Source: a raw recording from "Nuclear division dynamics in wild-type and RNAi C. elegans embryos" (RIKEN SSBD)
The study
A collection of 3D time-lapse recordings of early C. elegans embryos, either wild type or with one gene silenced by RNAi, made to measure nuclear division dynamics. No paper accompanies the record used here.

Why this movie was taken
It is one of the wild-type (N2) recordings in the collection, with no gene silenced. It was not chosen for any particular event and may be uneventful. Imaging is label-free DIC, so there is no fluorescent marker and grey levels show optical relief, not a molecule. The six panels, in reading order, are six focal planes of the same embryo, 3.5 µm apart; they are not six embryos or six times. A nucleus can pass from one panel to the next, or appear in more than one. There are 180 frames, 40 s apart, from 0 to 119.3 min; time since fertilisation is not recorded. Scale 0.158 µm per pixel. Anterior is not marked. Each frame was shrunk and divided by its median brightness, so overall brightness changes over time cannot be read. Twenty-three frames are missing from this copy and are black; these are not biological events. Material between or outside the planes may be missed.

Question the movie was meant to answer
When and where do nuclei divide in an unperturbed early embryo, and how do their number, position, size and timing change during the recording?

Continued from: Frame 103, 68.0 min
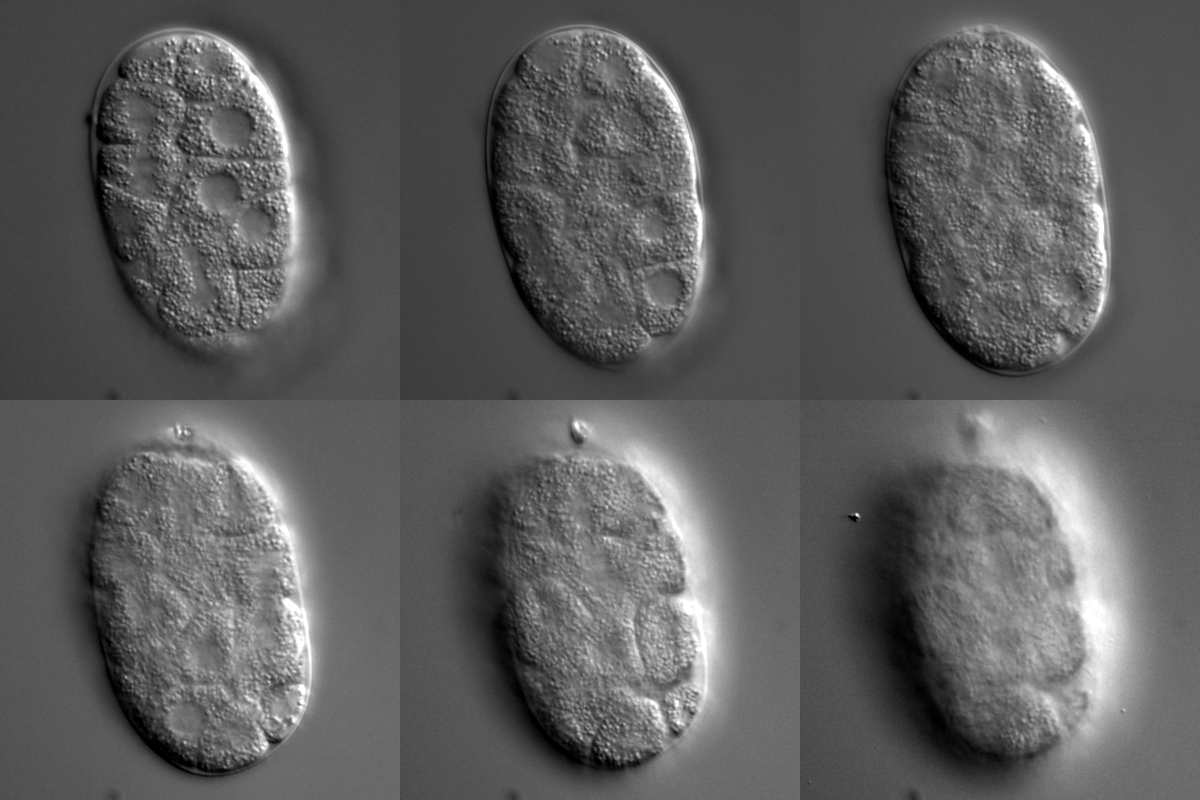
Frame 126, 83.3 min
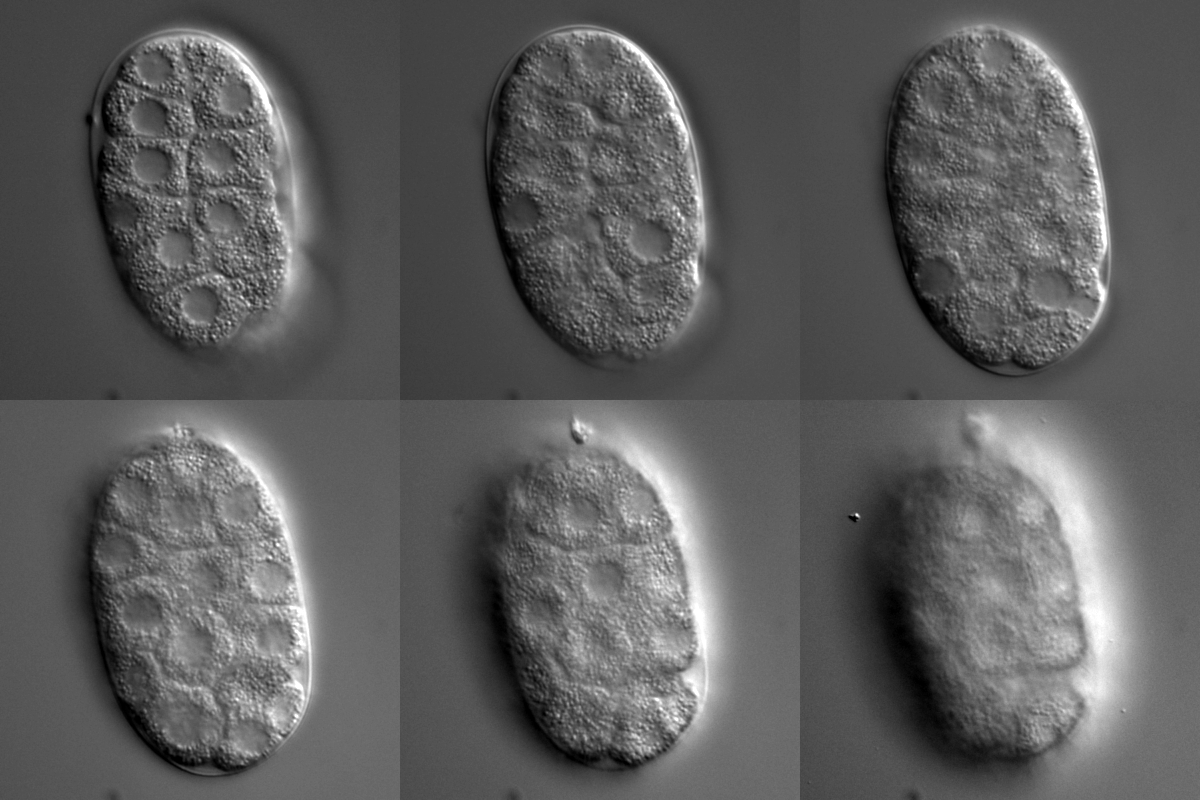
The embryo completes the fourth AB round and then probably begins gastrulation. Smooth AB nuclei re-form from about 69 to 73 min and remain intact at 83.3 min, already close to the 17-minute interval between their last two breakdowns, so this cycle is probably lengthening again. The presumed P4 and D also rebuild nuclei by about 70 min.

MSa and MSp divide next, about 22 minutes after their mother. Their nuclei stay round through 76.0 min but are lost by 77.3 to 78.0 min, when the cells form a broad clear-edged mass with a dent in its outer surface. Furrows follow by 78.7 to 79.3 min. By 83.3 min three smaller nuclei lie in a row here, though the most anterior could belong to an AB neighbour.

The two E daughters keep intact nuclei throughout, but each sinks about one plane deeper, roughly 3.5 µm. In other work, gastrulation begins at the 26-cell stage as Ea and Ep internalise by apical myosin contraction while neighbours extend over them [PMC3583717]. Rolling could contribute here, and closure is not resolved. The small posterior cell persists, supporting its identity as P4. The expected count is about 26.

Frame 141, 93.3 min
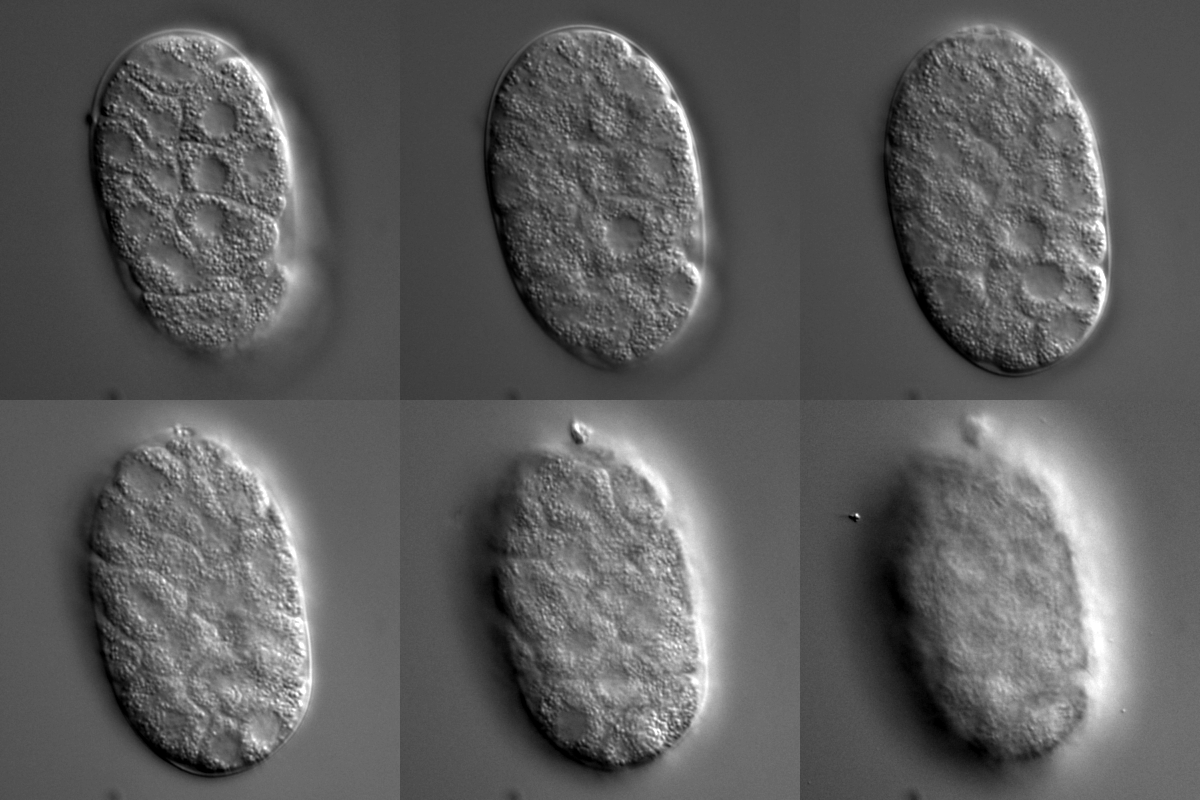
The C lineage divides first, and the AB lineage then enters its next round of mitosis. Two large posterior nuclei, probably Ca and Cp, lose their outlines between about 84 and 86 min. Clefts cut the posterior pole at 86.6 to 88.0 min and small nuclei appear beside them by 88.6 min, so there are probably four C cells.

AB nuclei remain round and crisp through 88.0 min. Those on one shallow flank blur by 92.0 min, and most superficial and deep ones are gone by 93.3 min, leaving elongated clearings and newly oblique boundaries. This suggests envelope breakdown, spindle elongation and, in the leading cells, early cytokinesis; most furrows are unresolved. Breakdown comes about 25 min after the last AB round, against 17 and 14–15 min before, so the cycle has lengthened again, as expected as cells become smaller.

Three shallow nuclei in a row, probably MS granddaughters, stay intact. Both E daughters also keep intact nuclei some 30 min after their birth, supporting their cell-cycle pause. The anterior E nucleus shifts inward and reaches the third plane, consistent with continuing ingression, although pushing by dividing AB cells could contribute. A small ventral nucleus beside Ep, probably P4's, and a larger posterior one, probably D's, are also intact.

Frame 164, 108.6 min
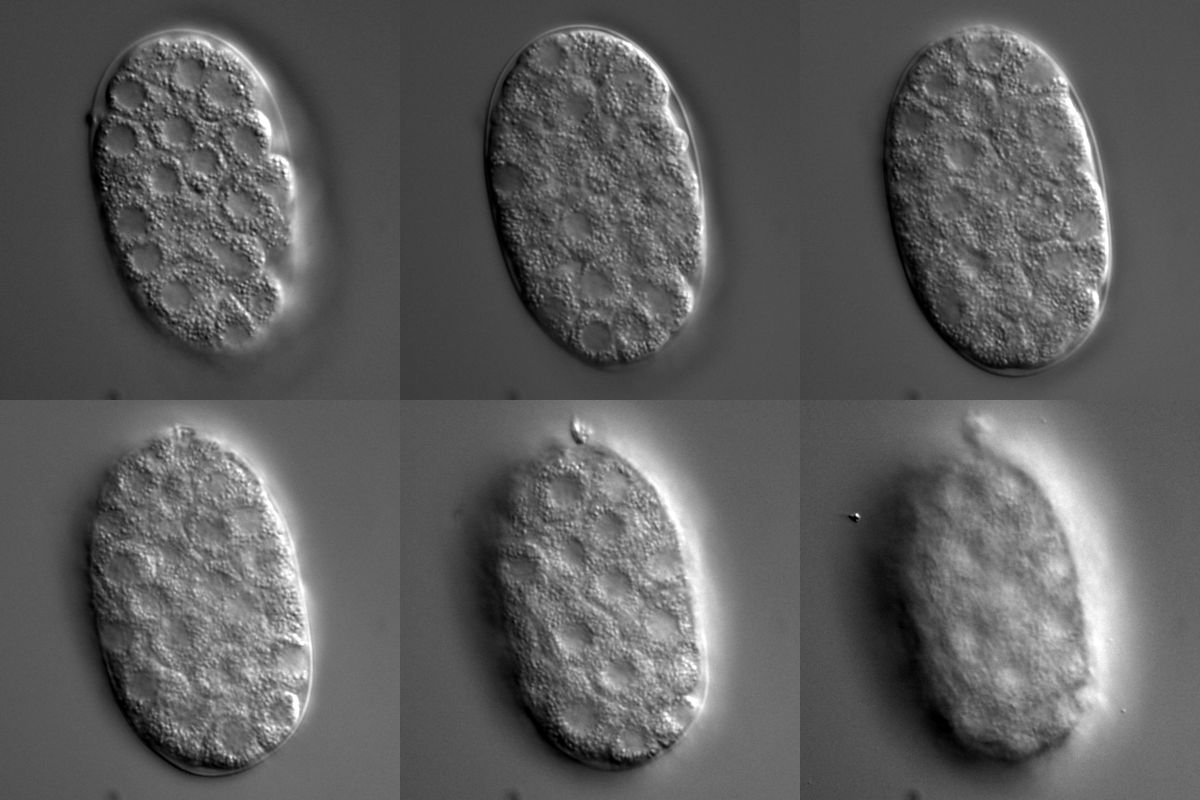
The AB lineage finishes its fifth round, then the slower endoderm, mesoderm and posterior cells divide. Small AB nuclei have re-formed by 98.6 min, about 6 min after the first breakdowns. They remain crisp at 108.6 min, roughly 4.5 to 5 µm across, in shallow and deep cells alike, suggesting interphase in about 32 AB cells.

The two nuclei tracked as E daughters enlarge at mid-depth through 101.3 min, lose their outlines by about 103.3 to 104 min, and give way to smaller nuclei nearby by 106.0 to 108.6 min. Ea and Ep have therefore probably divided into four E cells a little over 40 min after birth, matching the 40–42 min cycle known for them [PMC4152275]. Their mid-depth position beneath superficial nuclei supports internalisation, although surface closure is still unresolved.

The presumed MS granddaughters also lose their large nuclei between about 103 and 106 min, some 25 min after their mothers' breakdown, so they are probably dividing too. The posterior nucleus taken as D's fades by about 103 min, and clefts outline small rounded cells in its place by 105.3 min, so D has probably divided. The small ventral nucleus beside it, probably P4's, stays intact. The embryo should hold roughly 50 cells.

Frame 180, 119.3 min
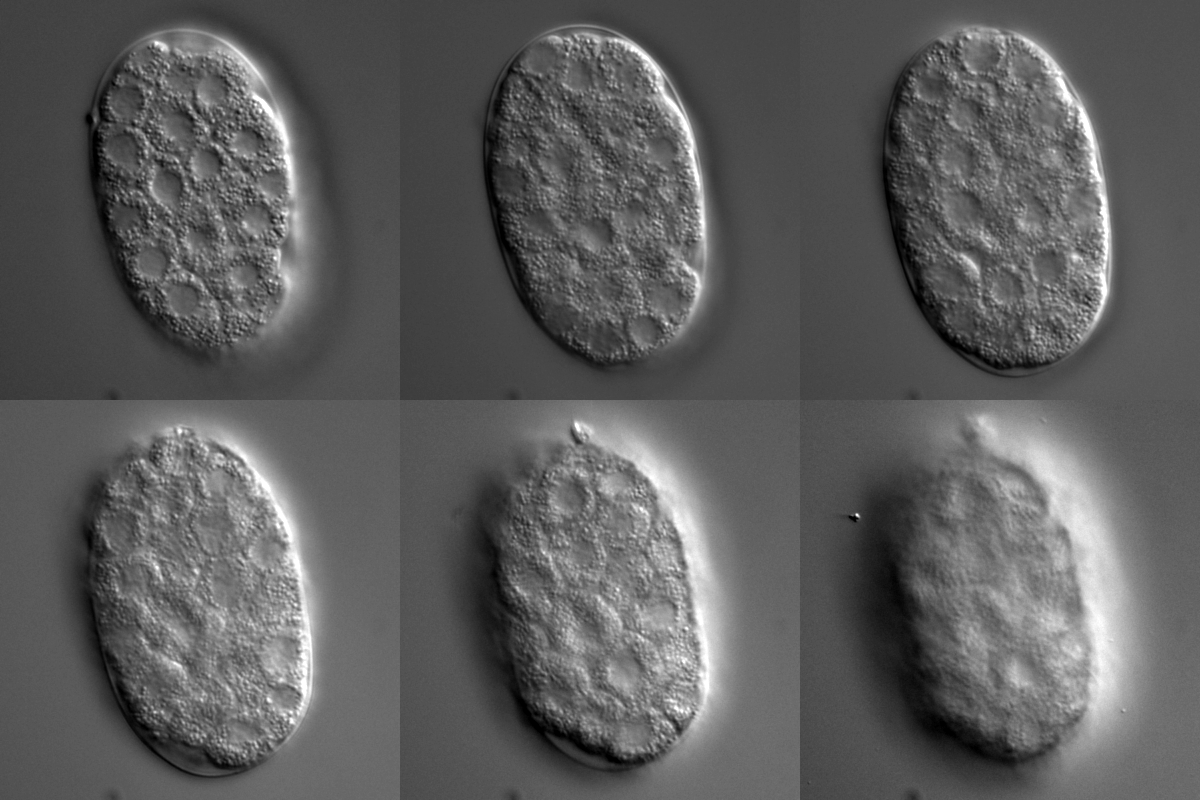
Most AB cells are still in a lengthened interphase, while later-dividing lineages settle after mitosis. Superficial nuclei, about 4.5 to 5 µm across, remain crisp at 119.3 min, some 27 min after the last AB breakdown. Most of these cells have therefore passed the previous 25-min interval, extending the slowing from about 14 to 15 and then 17 min. A few deeper nuclei become elongated, poorly outlined clearings by 117.3 to 119.3 min. Leading AB cells, or C cells last born near 88 min, may be entering mitosis, but no furrow is resolved.

At the posterior, the deep clefts around the small rounded cells fill by 110.6 to 114.0 min and small nuclei occupy the area, so the presumed D daughters and their neighbours have completed cytokinesis and adhered. The notched ventral flank also smooths as cells spread, probably after the MS divisions.

Paired mid-depth nuclei, possibly E cells, lie beneath a nearly continuous layer of superficial nuclei, supporting internalisation. Final closure and P4's fate remain unresolved as recording ends.

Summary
The embryo cleaves without growing, so each mitosis parcels the zygote's cytoplasm into smaller cells whose lineages run on different clocks. Two pronuclei, far apart at 0 min, touch by 0.7 min and centre by 2.7 min, and the zygote furrows unequally from about 7.3 min into AB and P1. AB loses its nuclear outline near 19 min and P1 shortly after, giving four cells by 30 min. AB-lineage outlines vanish again near 33, 48, 66 and 92 min, nearly in step. EMS and P2 follow later, furrowing near 39 and 42–43 min, then MS, E and C between about 57 and 63 min. P3 probably divides near 68 min, MSa and MSp near 78 min and the C daughters near 86 min. The presumed E daughters sink inward and divide only near 103 min, about when D probably divides. By 119 min small interphase nuclei cover the surface. PAR polarity, cortical pulling, Notch and Wnt are known from other work; this movie shows only their likely geometric consequences.

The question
The movie answers it partly: clearly to about eight cells, less so afterwards. Nuclei rise from two pronuclei to four by 30.0 min, eight by about 45 min and probably fifteen near 63.3 min. About 26 and 50 are expected counts, not direct ones. Divisions start mid-embryo; within each early round AB goes first and the germline last. AB intervals run about 14, 15, 17–18 and 25 min, and most AB nuclei remain intact 27 min into the last cycle. AB-lineage nuclei shrink from about 9.5 µm at two cells to 7–7.5 µm in the four AB cells and 4.5–5 µm at the end. Breakdown is inferred from lost outlines; spindles, some furrows and late identities are unresolved.

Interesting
1. The cell group rolls about its long axis at 34–37 and near 50.7 min, as AB cells divide, and rocks back and forth as EMS (39 min) and P2 (43 min) furrow. Elongating spindles in a confined eggshell may drive this, or inward force from constricting rings, which turns compressed two-cell embryos [PMC11194556]. I am confident of the rolling, less of its cause. Test: track nuclei in 3D with labelled spindles and myosin, varying compression and disrupting elongation or ring constriction separately.

2. The presumed E nuclei sink at least one plane and stay undivided for about 40 min while neighbours divide, as known for Ea and Ep [PMC4152275]. The pause may give endoderm time to internalise. Confidence is moderate, since rolling also shifts depth and closure was never resolved. Test: label membranes and E nuclei, force early E division, and measure ingression.

3. AB nuclei become smaller as their cycles lengthen, which could reflect limiting cytoplasmic components or a changing nucleus-to-cell ratio. In other work, cycle duration follows cell volume by a power law whose strength differs between lineages [PMC4309120], so size and lineage programming may both act. The trend here is clear, its cause is not. Test: compare small, large and polyploid embryos with histone and replication markers.

